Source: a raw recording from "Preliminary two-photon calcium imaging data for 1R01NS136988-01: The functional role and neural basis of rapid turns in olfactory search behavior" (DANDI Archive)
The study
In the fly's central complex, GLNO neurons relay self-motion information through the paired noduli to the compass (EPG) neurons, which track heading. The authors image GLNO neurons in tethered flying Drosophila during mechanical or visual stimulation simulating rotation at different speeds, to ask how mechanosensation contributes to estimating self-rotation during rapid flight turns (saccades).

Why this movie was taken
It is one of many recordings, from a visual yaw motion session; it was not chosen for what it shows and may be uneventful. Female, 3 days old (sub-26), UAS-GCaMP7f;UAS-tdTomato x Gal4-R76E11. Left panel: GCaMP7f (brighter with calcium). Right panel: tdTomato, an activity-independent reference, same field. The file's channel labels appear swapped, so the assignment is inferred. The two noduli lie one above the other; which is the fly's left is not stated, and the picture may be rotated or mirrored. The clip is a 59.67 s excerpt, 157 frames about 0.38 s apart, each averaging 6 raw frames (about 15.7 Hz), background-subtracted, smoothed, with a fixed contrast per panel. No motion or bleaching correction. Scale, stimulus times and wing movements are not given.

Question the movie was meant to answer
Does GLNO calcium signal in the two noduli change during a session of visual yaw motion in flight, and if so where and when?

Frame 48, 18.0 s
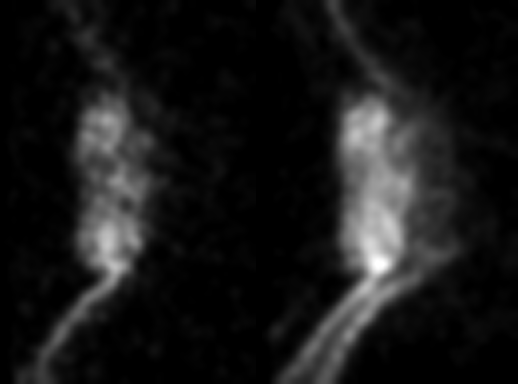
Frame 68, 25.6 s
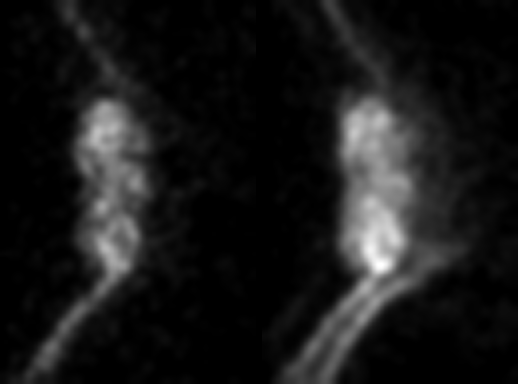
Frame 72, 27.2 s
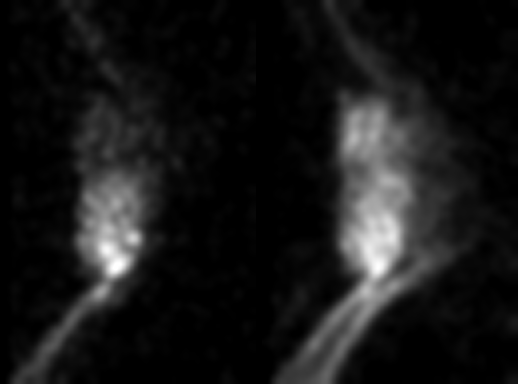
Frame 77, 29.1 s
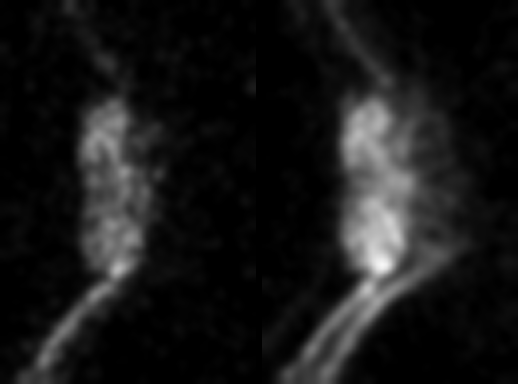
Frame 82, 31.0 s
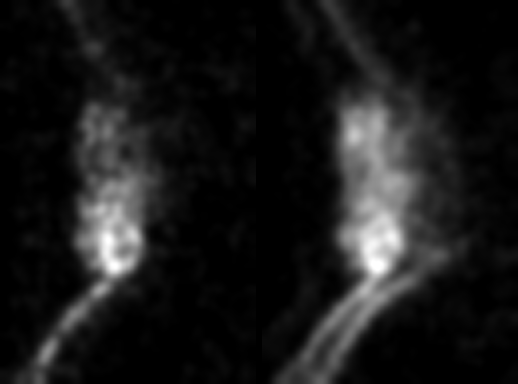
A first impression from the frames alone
The 12.6 s cycle seems to hold about four slots of roughly 3 s: three favour the lower nodulus, then one strongly favours the upper. Seen: lower-side peaks fall near 11.9, 15.3 and 18.7 s, then the upper leads at 20.7-22.2 s. Lower peaks near 24.1, 27.2 and 31.0 s precede the upper lead at 33.3-34.8 s. Those near 37.1, 40.2 and (brief) 43.2 s precede the upper lead of 45.9-47.4 s, and those near 50.5, 52.8 and 56.2 s precede 58.5 s onward. The notes give the 12.6 s period but not this inner 3:1 order. Inference: 12.6 s divided by four is about 3.15 s, so the stimulus may be a chain of equal segments differing in direction or speed, and GLNO activity may report each one. An unequal number of lower and upper slots could also mean that balanced stimuli are read through a biased steering state.

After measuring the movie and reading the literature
Two opposite responses per cycle, not four
In flying flies shown turning scenes, two paired brain regions take turns brightening about 6.3 seconds apart on a roughly 12.6-second cycle that falls at a similar point in five flies' recordings, which suggests a repeating stimulus and not three steps one way followed by one the other.

Not testable here: no stimulus or wing log is available, so what drives the activity is inferred. 

GLNO neurons carry self-rotation signals into the paired noduli. The first reader saw a 12.6 s cycle made of four slots of about 3 s, three favouring the lower nodulus and one the upper.

The events are real. The noduli alternate (r -0.87), the listed peaks are present, and the cycle repeats (autocorrelation 0.65 at 12.6 s). tdTomato is nearly steady, displacement is sub-pixel and no frames repeat. Averaging six raw frames keeps 97.6% of a 3.15 s signal, so it neither created nor hid one. A one-minute excerpt holds under five cycles.

The grouping is not supported. Power lies at the fundamental and third harmonic; 3.15 s is indistinguishable from noise. The best 3.15 s slots are one clearly lower, one clearly upper half a cycle later, and two near neutral. A two-response model fits modestly better than 3:1 models when phase is free (0.71 against 0.63-0.67), but worse at my first fixed phase (0.39 against 0.52). So 3:1 is unlikely, not excluded.

The first reader's idea of a stimulus chain gains support. Clips begin at different times in their recordings, yet the five visual flies agree in phase: p 0.001-0.002 with period scanned, 0.011-0.012 without this movie. With windows set from the other flies, the lower-window balance exceeds the upper-window balance in 22 of 24 cycles in five visual flies. The upper window lies below the rest of the cycle in 24 of 24, the lower above it in 19 of 24. The mechanosensory fly gives 2, 1 and 1 of 4. The five-fly mean mirrors itself at half a cycle (r 0.95; 0.88 without main).

Against it: sub-21 contributes 3 of 5 cycles and its best template offset is 2.9 s. Sub-31 and sub-21 alone do not align significantly (p 0.09-0.10). Antisymmetry within single flies can be weak (0.34-0.44), and several pairwise correlations are near zero. The box model also underpredicts the third harmonic (0.07 against 0.17).

The best account is a repeated yaw stimulus with opposite drive half a cycle apart. Its directions and gaps are untested. Rebound, steering or a two-frequency stimulus could explain the smaller peaks.

The record announces GLNO yaw responses without giving a trace. The nearest opened paper reports opposite nodulus signals in P-EN neurons of walking flies; locust nodulus neurons are yaw-tuned. What is left as new is a GLNO example in flight, essentially the experiment's expected result.

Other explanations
1) Four equal slots, three lower and one upper: no 3.15 s power, two slots near neutral, h2 0.07 against 0.15 simulated; box r 0.63-0.67 against 0.71, so not decisively excluded. About 8%. 2) Sum of two sinusoids near 0.0785 and 0.235 Hz (free fit ratio 2.99, R2 0.60): fits main well, but sub-18 and sub-27 have a clear 0.16 Hz component. About 15%. 3) Rebound or voluntary steering in the gaps producing the flanking peaks, as an addition to the main account: compatible, wings unrecorded. About 45%. 4) Biased steering state: 3:1 count is not evidence for it; untested. About 10%. 5) Self-generated rhythm: does not predict phase agreement on recording time. About 5%. 6) Motion, bleaching or display artefact: opposite GCaMP changes with nearly steady tdTomato. About 2%.

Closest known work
Nearest: PMC5440168 (Turner-Evans 2017; opened, passages): left-right nodulus difference of P-EN neurons follows turning velocity in walking flies in darkness. Same: opposite nodulus signals. Differs: P-EN not GLNO, walking, darkness in the passages read. PMC10175609 (locust; opened, passages): columnar neurons innervating the noduli are tuned to yaw direction, tested with 5-6 s motion then stationary phases; names GLNO as counterpart of TN neurons. Differs: electrophysiology, locust, other class. PMC9477501 (opened, passages): GLNO inputs to PEN; connectome. PMC6283239 (opened, passages): R76E11 labels the NO1 neuron; anatomy. PMC11703117 and PMC7793622 seen in searches, not opened. Left as new, relative to these: calcium signals of GLNO neurons in flight with a cycle shared across flies. Published GLNO recordings may exist outside the searched library.

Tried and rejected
3.15 s power against AR(1) noise: not found. Positive control: a simulated 3:1-with-dips schedule gives h4 0.09 and h2 0.15 against 0.03 and 0.07 seen; plain LLL-U lacks h4, so h4 alone cannot reject it, but h2 argues against it. Six equal 2.1 s alternations: r 0.41. Fixing the box phase to my first cross-fly estimate gave r 0.39 for the two-response model and 0.52 for a 3:1 model; only with phase free did the two-response model lead. Sample-by-sample cross-fly correlation: 0.61 and 0.57 for main with sub-27 and sub-31, 0.52 for sub-18 with sub-27, but 0.03 to 0.19 or negative for other pairs. Across-cycle SD did not mark stimulus windows clearly in the five-fly mean. The mechanosensory control is one fly with unknown stimulus timing.

